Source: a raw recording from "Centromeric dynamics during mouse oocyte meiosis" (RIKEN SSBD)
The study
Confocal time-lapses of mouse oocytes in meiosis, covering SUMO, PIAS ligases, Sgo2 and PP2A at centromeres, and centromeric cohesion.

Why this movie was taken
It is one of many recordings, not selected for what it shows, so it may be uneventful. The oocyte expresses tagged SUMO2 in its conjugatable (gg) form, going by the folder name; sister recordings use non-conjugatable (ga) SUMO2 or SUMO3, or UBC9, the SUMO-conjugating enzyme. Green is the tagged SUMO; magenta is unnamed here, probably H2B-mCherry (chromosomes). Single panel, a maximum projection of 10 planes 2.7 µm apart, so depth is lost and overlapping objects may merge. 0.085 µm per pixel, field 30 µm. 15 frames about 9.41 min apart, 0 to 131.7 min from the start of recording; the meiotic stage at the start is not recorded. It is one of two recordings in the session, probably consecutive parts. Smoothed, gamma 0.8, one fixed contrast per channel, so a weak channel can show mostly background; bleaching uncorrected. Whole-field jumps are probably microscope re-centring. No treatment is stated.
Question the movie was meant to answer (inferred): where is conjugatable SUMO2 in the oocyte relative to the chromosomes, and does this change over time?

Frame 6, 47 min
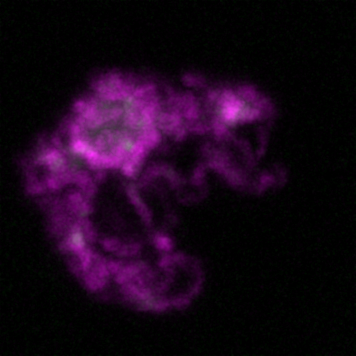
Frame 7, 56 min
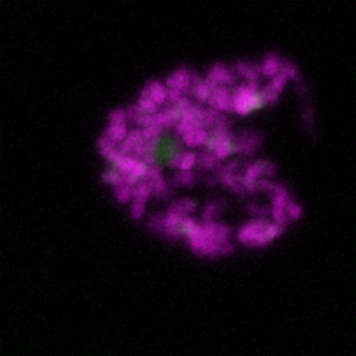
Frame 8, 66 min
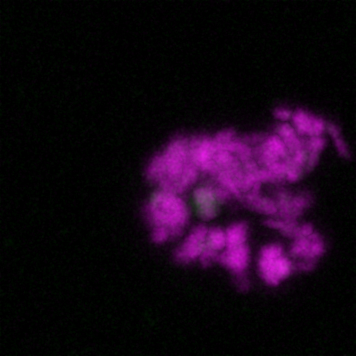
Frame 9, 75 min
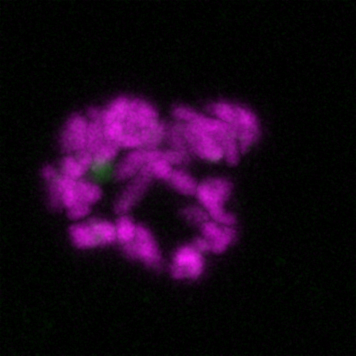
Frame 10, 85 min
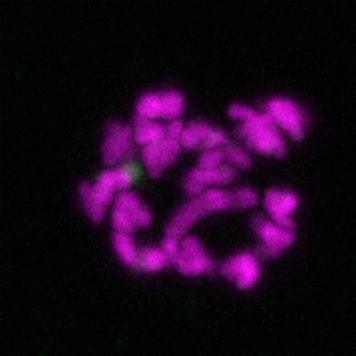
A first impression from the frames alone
A SUMO2 body that is probably a nucleolar remnant outlives the nucleus and shrinks, ending free of chromosomes. Seen: SUMO2 fills the chromatin shell at 47 min after the soluble pool disappears. A compact body of about 2 micrometres appears near that site at 56 min and shrinks to about 1 micrometre, losing its chromosome neighbours. In late frames its peak stays steady while it narrows, which suggests loss from the surface or contraction rather than plain bleaching. Inference: part of the nucleolar core may be SUMO-rich and dissolve slowly in cytoplasm. An aggregate of overexpressed SUMO2, or a leftover prophase body, remains possible because the 47-56 min transition is one interval.

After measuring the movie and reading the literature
SUMO2 ball outlasts the egg's nucleus and shrinks
In two of three mouse eggs filmed losing their nucleus, a ball carrying the protein tag SUMO2 was left near where the nucleolus had been, shrank from roughly 2-2.7 to 1 micrometre over 75 minutes, and ended apart from the chromosomes; whether it is a piece of the nucleolus was not tested.

Fully grown mouse oocytes hold a large inactive nucleolus, often wrapped in chromatin, that disappears when the nucleus breaks down. What is untested comes first: no nucleolar marker is imaged, one 9.4-min gap separates the last nucleolus-like disc from the body described here, and no movie I opened of non-conjugatable SUMO covers breakdown.

Seen, in 2 of 3 SUMO2 oocytes covering breakdown: after soluble SUMO2 has gone, green fills the collapsed chromatin shell, with H2B peaking outside it (main). One frame later a round body lies near that site. Its half-maximum diameter falls from 2.02 to 0.98 um in the main movie and from 2.67 to 1.00 um in L19 over 75 min, above the 0.5-0.63 um of the smallest spots. It ends about 4 and 3 um from chromatin in projection with almost no H2B. The third oocyte, L25, has no chromatin ring, shows the disc in one frame and no round body later; its chromosomes are partly out of field in frames 10-12, so that negative is not firm. One UBC9 oocyte shows a central body in the collapsed shell that shrinks by the next frame and is not detected from frame 7.

How it shrinks is less clear than first stated. Over the first 28 min the peak rises by about 60% in both oocytes while the summed signal stays roughly flat, which fits compaction. Afterwards the sum falls (95 to 25 in main), which fits loss, with bleaching as a partial contributor. L19's peak nearly halves in its last frame.

Could the processing have made it? The projection could overlay separate objects, so the position inside the shell, and any contact with chromosomes, is uncertain; separation in projection is real separation. Planes 2.7 um apart make peaks jitter and could affect sums. Fixed contrast and smoothing cannot create a body that narrows and moves in two movies.

The nucleolar remnant is the best reading (about 0.65). A leftover prophase body (0.2) stays open: both positive oocytes had one at the nucleolar edge, and in main it was still the brightest green object at 38 min, although no body of that size is seen at 47 min. An aggregate of overexpressed protein is also possible.

The nearest paper opened, PMC9194678, reports endogenous SUMO2/3 in the oocyte nucleolus; PMC11503394 reports gradual karyosphere disassembly. What is left as new is the size and signal course of a SUMO2 body in two oocytes. The source paper was not readable and searches ran out.

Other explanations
1. Leftover prophase SUMO2 body, about 0.2. FOR: both positive oocytes had a bright body at the nucleolar edge, L25 only a small spot; in main it is still the brightest green object at frame 5 (max 217; display-saturated in frames 1-4), so it did not vanish before the last frame with an intact nucleus; the UBC9 oocyte also had a bright spot in the nucleolar region at frame 2. AGAINST: at frame 6 no 2-um body is seen, only the disc and small spots, and in L19 the body is 2.67 um at frame 7. 2. Aggregate of overexpressed SUMO2 or its conjugates formed at breakdown, about 0.12. FOR: expression uncontrolled, no control covers breakdown. AGAINST: similar place and time course in two oocytes; a UBC9 body too, though UBC9 could join such an aggregate. 3. Bleed-through, hot spot or display artefact, about 0.03: no magenta counterpart late, moves between frames, repeats. 4. Bleaching alone: uniform loss does not narrow a half-maximum width, but it may account for some of the fall in sum.

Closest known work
PMC9194678 (opened, passages), nearest: endogenous SUMO2/3 with PML clients in the nucleolus and pericentromeric heterochromatin of maturing mouse oocytes. Same: nucleolar SUMO. Differs: no shrinking remnant after breakdown in the passages read. PMC11503394 (opened, passages): the karyosphere 'gradually disintegrates, though it remains structurally recognizable for some time' after breakdown in mouse. Same: slow disassembly. Differs: no SUMO or size course in the passages read. PMC4016838 (opened, passages): Hoechst time-lapse, condensation at the nucleolar site in SN and nucleolar disappearance in NSN oocytes. Differs: no nucleolar protein followed. PMC8082495 (opened, passages): fibrillarin-GFP in SN/NSN oocytes; passages read do not follow it after breakdown. Left as new: the size and signal course of a SUMO2 body after breakdown in 2 oocytes.

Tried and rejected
Gaussian fits had negative baselines at frames 7-8, so half-maximum areas were used. My earlier reading, loss rather than contraction throughout, is withdrawn: sums are flat in frames 7-10. The automatic blob search hit a rim spot in L19 frame 6, so no disc sum is given there; in UBC9 frame 4 the half-maximum test hit another spot (eqD 1.06 um), so the radial profile was used; the UBC9 frame 6 spot (1.29 um, peak 14) was not verified as the same body. The disc-to-body signal ratio in main (821 to about 90) is rough: the disc sum includes background and chromosome signal. In L25 the compact-spot test gave z 24-43 and ratio to chromatin 3.4-4.0 from frame 10, but 8.2 at frame 9 (a broad chromatin clump), inside the positives' 7-15; its chromosomes also run off the field's left edge in frames 10-12, so its negative is not firm. SUMO3ga_1 was not opened. The last literature search was refused.

